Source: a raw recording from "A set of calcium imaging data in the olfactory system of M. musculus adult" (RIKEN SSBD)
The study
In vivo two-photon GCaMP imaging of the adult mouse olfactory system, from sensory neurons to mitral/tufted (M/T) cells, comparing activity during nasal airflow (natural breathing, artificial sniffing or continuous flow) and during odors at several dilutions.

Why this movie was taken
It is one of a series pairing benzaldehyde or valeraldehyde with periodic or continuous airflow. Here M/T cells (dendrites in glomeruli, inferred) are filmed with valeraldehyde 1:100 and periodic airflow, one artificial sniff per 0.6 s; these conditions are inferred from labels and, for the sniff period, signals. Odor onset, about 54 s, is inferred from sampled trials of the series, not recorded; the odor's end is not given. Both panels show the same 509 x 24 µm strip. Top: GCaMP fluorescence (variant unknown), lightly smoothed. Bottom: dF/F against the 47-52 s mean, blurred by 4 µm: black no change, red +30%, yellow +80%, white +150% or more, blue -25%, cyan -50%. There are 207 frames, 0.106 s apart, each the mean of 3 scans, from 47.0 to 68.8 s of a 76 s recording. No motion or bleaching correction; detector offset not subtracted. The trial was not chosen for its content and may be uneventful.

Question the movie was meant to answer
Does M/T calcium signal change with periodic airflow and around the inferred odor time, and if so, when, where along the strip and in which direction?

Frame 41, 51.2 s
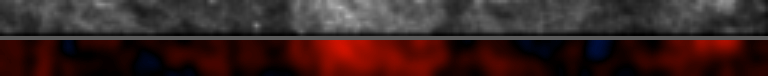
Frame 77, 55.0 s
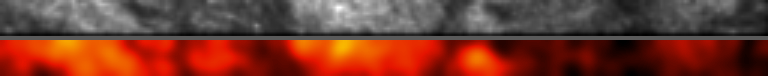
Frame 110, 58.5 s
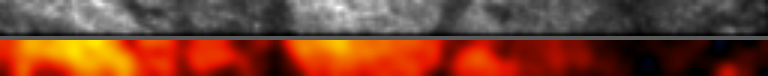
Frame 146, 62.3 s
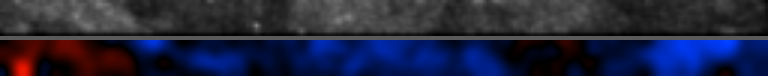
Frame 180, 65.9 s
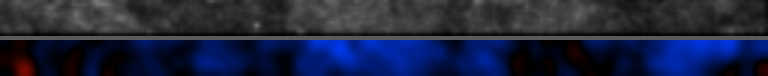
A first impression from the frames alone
Odor turns a synchronous airflow rhythm into a fixed order: the near-end M/T dendrites lead the central ones by about 0.1 s on every sniff. Seen: under airflow alone the glomeruli rise and fall together. From 54.5 s the near-end patch rises while the central glomerulus is still low, and at 58.7, 59.4 and 60.0 s it is high again while the central one sits near its trough. The lead nearly vanishes after odor. Known: the latency of sensory axons within a sniff depends on how well their receptor matches the odor. Inference: mechanical airflow drive gives all glomeruli a common clock, and odor affinity shifts some of them earlier on it. A larger response crossing threshold sooner, or slower inhibition-shaped timing in the central glomerulus, could contribute.

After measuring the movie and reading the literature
Odor makes some glomeruli pulse earlier each sniff
In two recordings of one strip of living mouse olfactory bulb, output-cell dendrites pulsed nearly together with each puff of air, but during valeraldehyde the near-end group ran about 0.1 second ahead of the central group on every measured puff, and most of that lead faded after the odor.

What cannot be said comes first. No movie here blocks mechanosensation, shows sensory axons, varies dilution, or gives valeraldehyde in continuous flow, so the cause of the timing shift is untested.

What is seen is solid. Each puff of air makes calcium rise and fall in mitral/tufted dendrites along the strip, nearly together. Before odor the near end leads the central glomerulus by 7 ms in this trial and 14 ms in its repeat; during valeraldehyde by 100 and 90 ms; afterwards by 29 and 23 ms. The lead is in 16 of 16 measured odor cycles in the two trials, and mean trough, half-rise, peak and half-fall are all early by 77-117 ms. On the first odor rise the near end is already at 1.7-1.8 times baseline while the central glomerulus is falling.

The raw-data handling is unlikely to have made this. Averaging three scans acts equally on both places and returns the true lag in a simulation; the smoothing is spatial; a fixed scan delay would not switch on with odor; clipped pixels and rows do not matter; and the excerpt includes cycles before and after. One caution: a slower calcium decay in one glomerulus could mimic up to 44 ms.

Several measurements qualify the first reader's account. Synchrony before odor is approximate, with one neighbor trailing by about 30 ms. Two further glomeruli also lead during odor, and the far end stays with the central one. Across five regions the lead goes with odor gain (rank correlation -0.9), so a stronger drive acting sooner fits part of it. It is not all: one neighbor modulates less than the central glomerulus yet leads by about 54 ms, and amplitude-matched bins near the end still lead by a median 81-83 ms. Against the extrapolated rhythm the central glomerulus is also delayed by about 20 ms, so inhibition may contribute.

Benzaldehyde does not reproduce this order in 0 of 4 movies: near and central are nearly together, and near is far out of step with the far end. Ordering also appears in 2 of 2 continuous-flow movies with no airflow rhythm beforehand, so a mechanical clock is not shown to be necessary.

It is not new in kind. The source is inferred to be Iwata, Kiyonari and Imai (Neuron 2017), unavailable here. The nearest paper opened, PMC12506969, summarizes it: odor shifts the phase of glomerulus-specific airflow oscillations, and the shift is lost without mechanical stimuli. Latency differences of this size are also known in sensory axons and glutamate input (PMC8059884). Left over are details of one strip: a clear example of odor phase coding.

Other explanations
1. Stronger response is simply earlier (about 15% as sole cause, likely a contributor). For: lead correlates with odor gain and mean rise (-0.9), first-cycle peak (-0.7) and modulation (-0.7; strip bins -0.57 and -0.51). Against: a static threshold would not move trough and peak, which move 77-117 ms; near's lag stays -106 to -88 ms while its amplitude falls from 0.208 to 0.128; amplitude-matched bins still lead.

2. Different calcium decay or indicator kinetics (about 10% as sole cause). For: a simulated zero-lag pair with decays of 0.1 and 0.3 s gives a false lead of 44 ms, so part of the 0.1 s could be waveform. Against: near rises on the first odor cycle while central is still falling, and far keeps central's phase.

3. Clipping or saturation (<3%). Near clips in 2.5-2.7% of samples; unclipped pixels and power transforms give the same lag; saturation would delay the fall, which is instead early.

4. Scan timing, 3-scan averaging or motion (<1%). See report; simulation returns 0 and 100 ms correctly when kinetics are equal.

5. Inhibition delays the central glomerulus (about 25% as contributor). Against the extrapolated rhythm central is delayed 18-23 ms, but near advances 53-74 ms.

6. Odor latency alone, without interaction with mechanosensation (about 50%). Benzaldehyde continuous flow is ordered; not testable for valeraldehyde here.

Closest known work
Nearest paper opened: PMC12506969. It cites and summarizes Iwata et al. 2017 (no PMC id; not opened): odor shifts the phase of airflow-driven M/T oscillations. Same in kind. Left as new is only detail: this strip's order and 0.1 s lag, which could not be checked against the original figures.

PMC8059884 (opened): glutamate on M/T dendrites and calcium in sensory axons. Same: glomerulus-specific latencies over a similar range (axons -91 to +189 ms, M/T glutamate -70 to +87 ms, 10th-90th percentile), consistent across repeated inhalations. Differs: no shift from an airflow-only rhythm in the passages read.

PMC6397951 (opened): glomerulus-specific onset latencies over about 150 ms, in juxtaglomerular cells; it also mentions odor-induced phase shifts.

PMC8578712 (opened): blocking postsynaptic excitation or GABA-B presynaptic inhibition hardly changes glutamate latency, favoring an input origin.

PMC6597857 (opened): inhalation-linked timing across bulb cell types under artificial inhalation.

PMC4267717 (opened): behavioral use of 13 ms timing differences; cites latency maps.

Spors 2006 (PMC6674558) and Wu 2017 (PMC6596515): tried, not in the open collection.

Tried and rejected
Rejected as sources of the lead: clipping, nonlinear intensity scaling, odd/even sampling, strip row, chance lag in equally long pre-odor windows, and 3-scan averaging. Only weakened: response size (correlated with lead, but amplitude-matched bins and cycles still lead) and kinetics (up to 44 ms in simulation). Withdrawn: the statement that response size does not predict order. Phase fits for the central glomerulus in early benzaldehyde cycles are unreliable (R2 0.27-0.31) and were used only from about 57 s. Phases before odor in continuous flow are noise. Absolute advance or delay depends on extrapolating the rhythm across 8-11 s and is less certain than relative lags.

